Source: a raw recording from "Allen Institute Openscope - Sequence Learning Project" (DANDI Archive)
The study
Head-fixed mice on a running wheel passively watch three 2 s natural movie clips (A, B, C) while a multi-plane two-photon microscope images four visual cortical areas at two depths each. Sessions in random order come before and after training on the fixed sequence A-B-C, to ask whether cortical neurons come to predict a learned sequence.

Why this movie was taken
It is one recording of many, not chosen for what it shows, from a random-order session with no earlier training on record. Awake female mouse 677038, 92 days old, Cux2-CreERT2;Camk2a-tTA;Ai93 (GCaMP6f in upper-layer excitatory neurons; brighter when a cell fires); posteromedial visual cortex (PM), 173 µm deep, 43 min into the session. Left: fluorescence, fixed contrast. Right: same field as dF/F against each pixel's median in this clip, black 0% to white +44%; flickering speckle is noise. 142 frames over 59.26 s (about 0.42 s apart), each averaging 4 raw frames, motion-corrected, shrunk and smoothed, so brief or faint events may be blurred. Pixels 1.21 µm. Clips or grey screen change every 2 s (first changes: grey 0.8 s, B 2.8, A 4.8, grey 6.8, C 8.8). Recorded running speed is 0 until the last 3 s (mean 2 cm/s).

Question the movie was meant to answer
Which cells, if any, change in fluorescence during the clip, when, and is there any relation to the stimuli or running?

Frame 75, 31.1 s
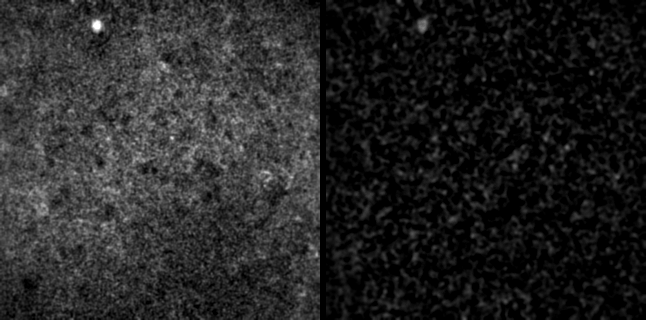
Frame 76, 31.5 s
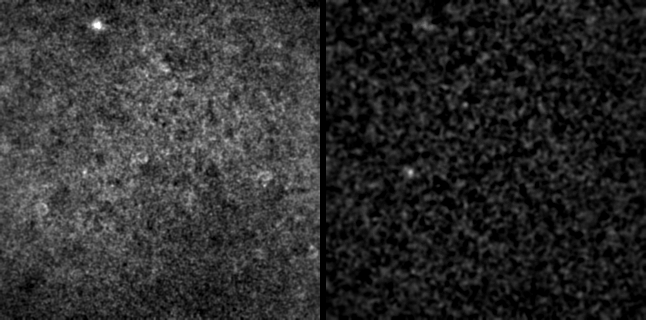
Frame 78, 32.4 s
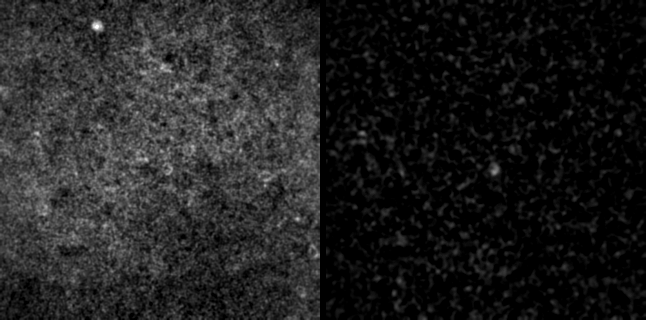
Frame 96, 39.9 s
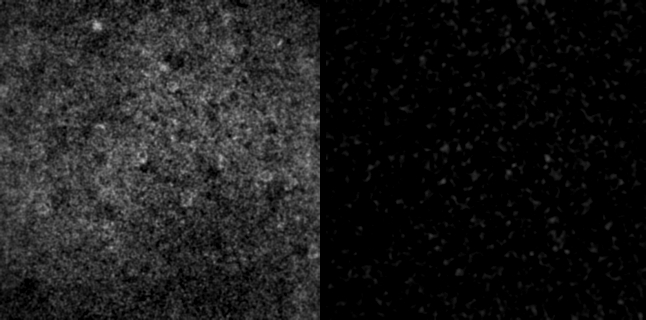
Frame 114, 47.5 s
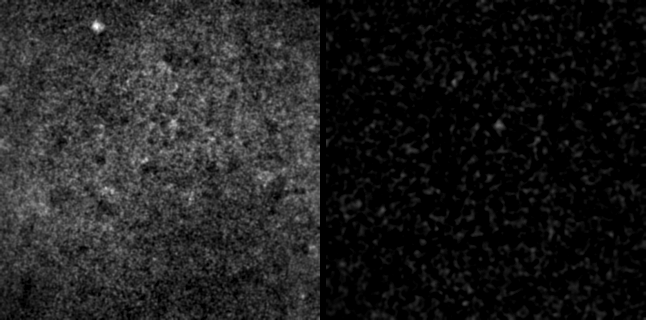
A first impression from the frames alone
The same two-neuron order repeats with nearly the same lag, late in clip A both times. The pyramidal-looking cell bursts at 26.1 s, then the first neuron starts rising at 26.5 s and bursts at 26.9 s. About 30 s later the pyramidal-looking cell bursts at 55.9 s, and the first neuron rises at 56.3 s and bursts at 56.7 s. These are the pyramidal cell's only two strong bursts, and both come 1.1-1.3 s after A began. The first neuron's rise starts before the next switch each time, so the switch did not start it. Possible readings are drive by successive content of A, a recurring spontaneous packet, shared arousal, or chance. The notes describe each event but not the repeated order. The first neuron also bursts without this leader (16.8, 18.9 s).

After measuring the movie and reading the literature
Two visual neurons repeat an order during one clip
In two of six complete showings of one movie clip a cell flared mid-clip and another flared as the clip ended, but two repeats cannot tell whether each cell answers its own moment of the clip or the pairing is luck, and nothing shows that one drives the other.

The deciding test, the full 10 Hz session with pupil size, cannot be run here, and the test that can be run came out against a special link: over six complete showings of clip A, F's bursting at the end of A is not significantly tied to P's bursting before it (2 of 2 with P, 1 of 4 without; exact p 0.20).

The events themselves are real. A triangular neuron (P) in the posteromedial visual area flares 1.26 s and 1.10 s into two showings of A, and a bright neuron (F) reaches full burst two frames (0.84 s) later both times. Dendrites light with the somata, the field is steady and no frames repeat. Peaks are clipped by the display, and averaging four raw frames blurs the lag by about 0.4 s, so 'nearly the same lag' is only as good as one frame.

One detail fails: F's rise before the clip change is present in 1 of 2 events. In the other, F is at baseline at frame 135 and the next frame overlaps or follows the change.

F does not need P. All four of its large onsets lie within 0.11 s of a clip change, three at an A ending, and two (16.81 and 18.91 s) come without P. P's weaker event at 48.3 s has no F burst after it. The simplest reading is that each cell answers its own moment of A, unreliably. The field supports this in part: onsets in other cells share clip and time more often than shuffles give (27 versus 11.0 pairs, p 0.0005), but two cells carry most of it, and without them the excess is weak (p 0.028, or 0.067 after background subtraction). One cell answers A onset in 6 of 6 showings; another answers C onset and does so again 24 days later in 8 of 8.

Against it: P is silent in 4 of 6 As here and 10 of 10 later; F never bursts after A later; F's A-ending response is not significant over six As (p 0.076); and two random bursts would match clip and time 8% of the time.

A wider ordered group is not shown. The excess of repeated ordered pairs (14 versus 5.3) vanishes without P and F (4 versus 2.45, p 0.21).

Sparse, time-locked but unreliable responses to movies are known in mouse V1 (PMC8397750), and movie-fields in AM-PM (PMC10619982). I put separate clip responses at about 50%, chance at 30%, shared gain at 13%, P leading F at 5%. What is seen is timing; visual cause and any link are inference.

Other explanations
1) Chance pairing of a rarely active cell with an often active one, about 30%. FOR: P and F-at-A-end over six As gives exact p 0.20 and the same 20% in simulation; circular-shift p 0.034 and random-trial p 0.015 are before correction for picking one pair from a field where 14-16 repeated ordered pairs meet a similar criterion. AGAINST: 2 of 2, and clip-locking of both.
2) Shared gain or arousal on top of visual drive, about 13%. FOR: 14 repeated ordered pairs versus 5.3 in within-clip trial shuffles (p 0.004); the low-threshold excess also appears in 4 of 5 other movies. AGAINST: removing P and F abolishes it (4 versus 2.45, p 0.21; strict 0 versus 0.07, p 1.0), so no wider group is shown; at the strict threshold 1 of 5 other movies shows an excess; without P and F the two A showings correlate 0.04 (0.18 with them). Pupil was not available.
3) P drives F, or an internal packet, about 5%. FOR: order, 2 of 2. AGAINST: F bursts twice without P (16.81, 18.91 s), and P's weak event has no F burst.
4) Display, motion, averaging: about 2% for the bursts. Averaging 4 raw frames limits lag to about +-0.4 s and could make 'nearly the same lag' out of different lags; it cannot create separate bursts of two cells about 240 um apart. The 59 s excerpt limits the count to 2.

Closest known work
PMC8397750 (opened in passages), nearest: mouse V1 L2/3 cells answer repeated movies with sparse, time-locked, stochastic episodes whose gain varies across weeks. Same: unreliable responses at fixed movie times, absent weeks later. Differs: V1, GCaMP6s, 30 s movie, 30 trials a session. Left as new: only that one named PM pair did this in order twice, which is not a finding in itself.
PMC10619982 (opened in passages): 97% of AM-PM units movie-tuned, mean movie-field 0.71 s. Differs: spikes, one continuous movie.
PMC8376248 (abstract only): L2/3 ensembles across weeks; co-activity, not order.
PMC10849505 (abstract only): sequence learning in V1; this session precedes training.

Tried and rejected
Unsaturated halo trace: confirms bursts, no F rise at frame 135. A three-step chain P-F-c3 (frames 66 and 137): c3's frame-137 burst follows C onset, its preferred event, though frame 66 was in B. A wider ordered packet: gone once P and F are removed. Reliable A-ending response of F: p 0.076. A second A-onset cell (c20): p 0.045 here but not held later (p 0.85), a case against stable clip-locking. Low-threshold events in dim rec_16014721 (502 ROIs) are probably noise. Whole-field brightness explains nothing at the key frames (0.55-1.63 against median 1.3).

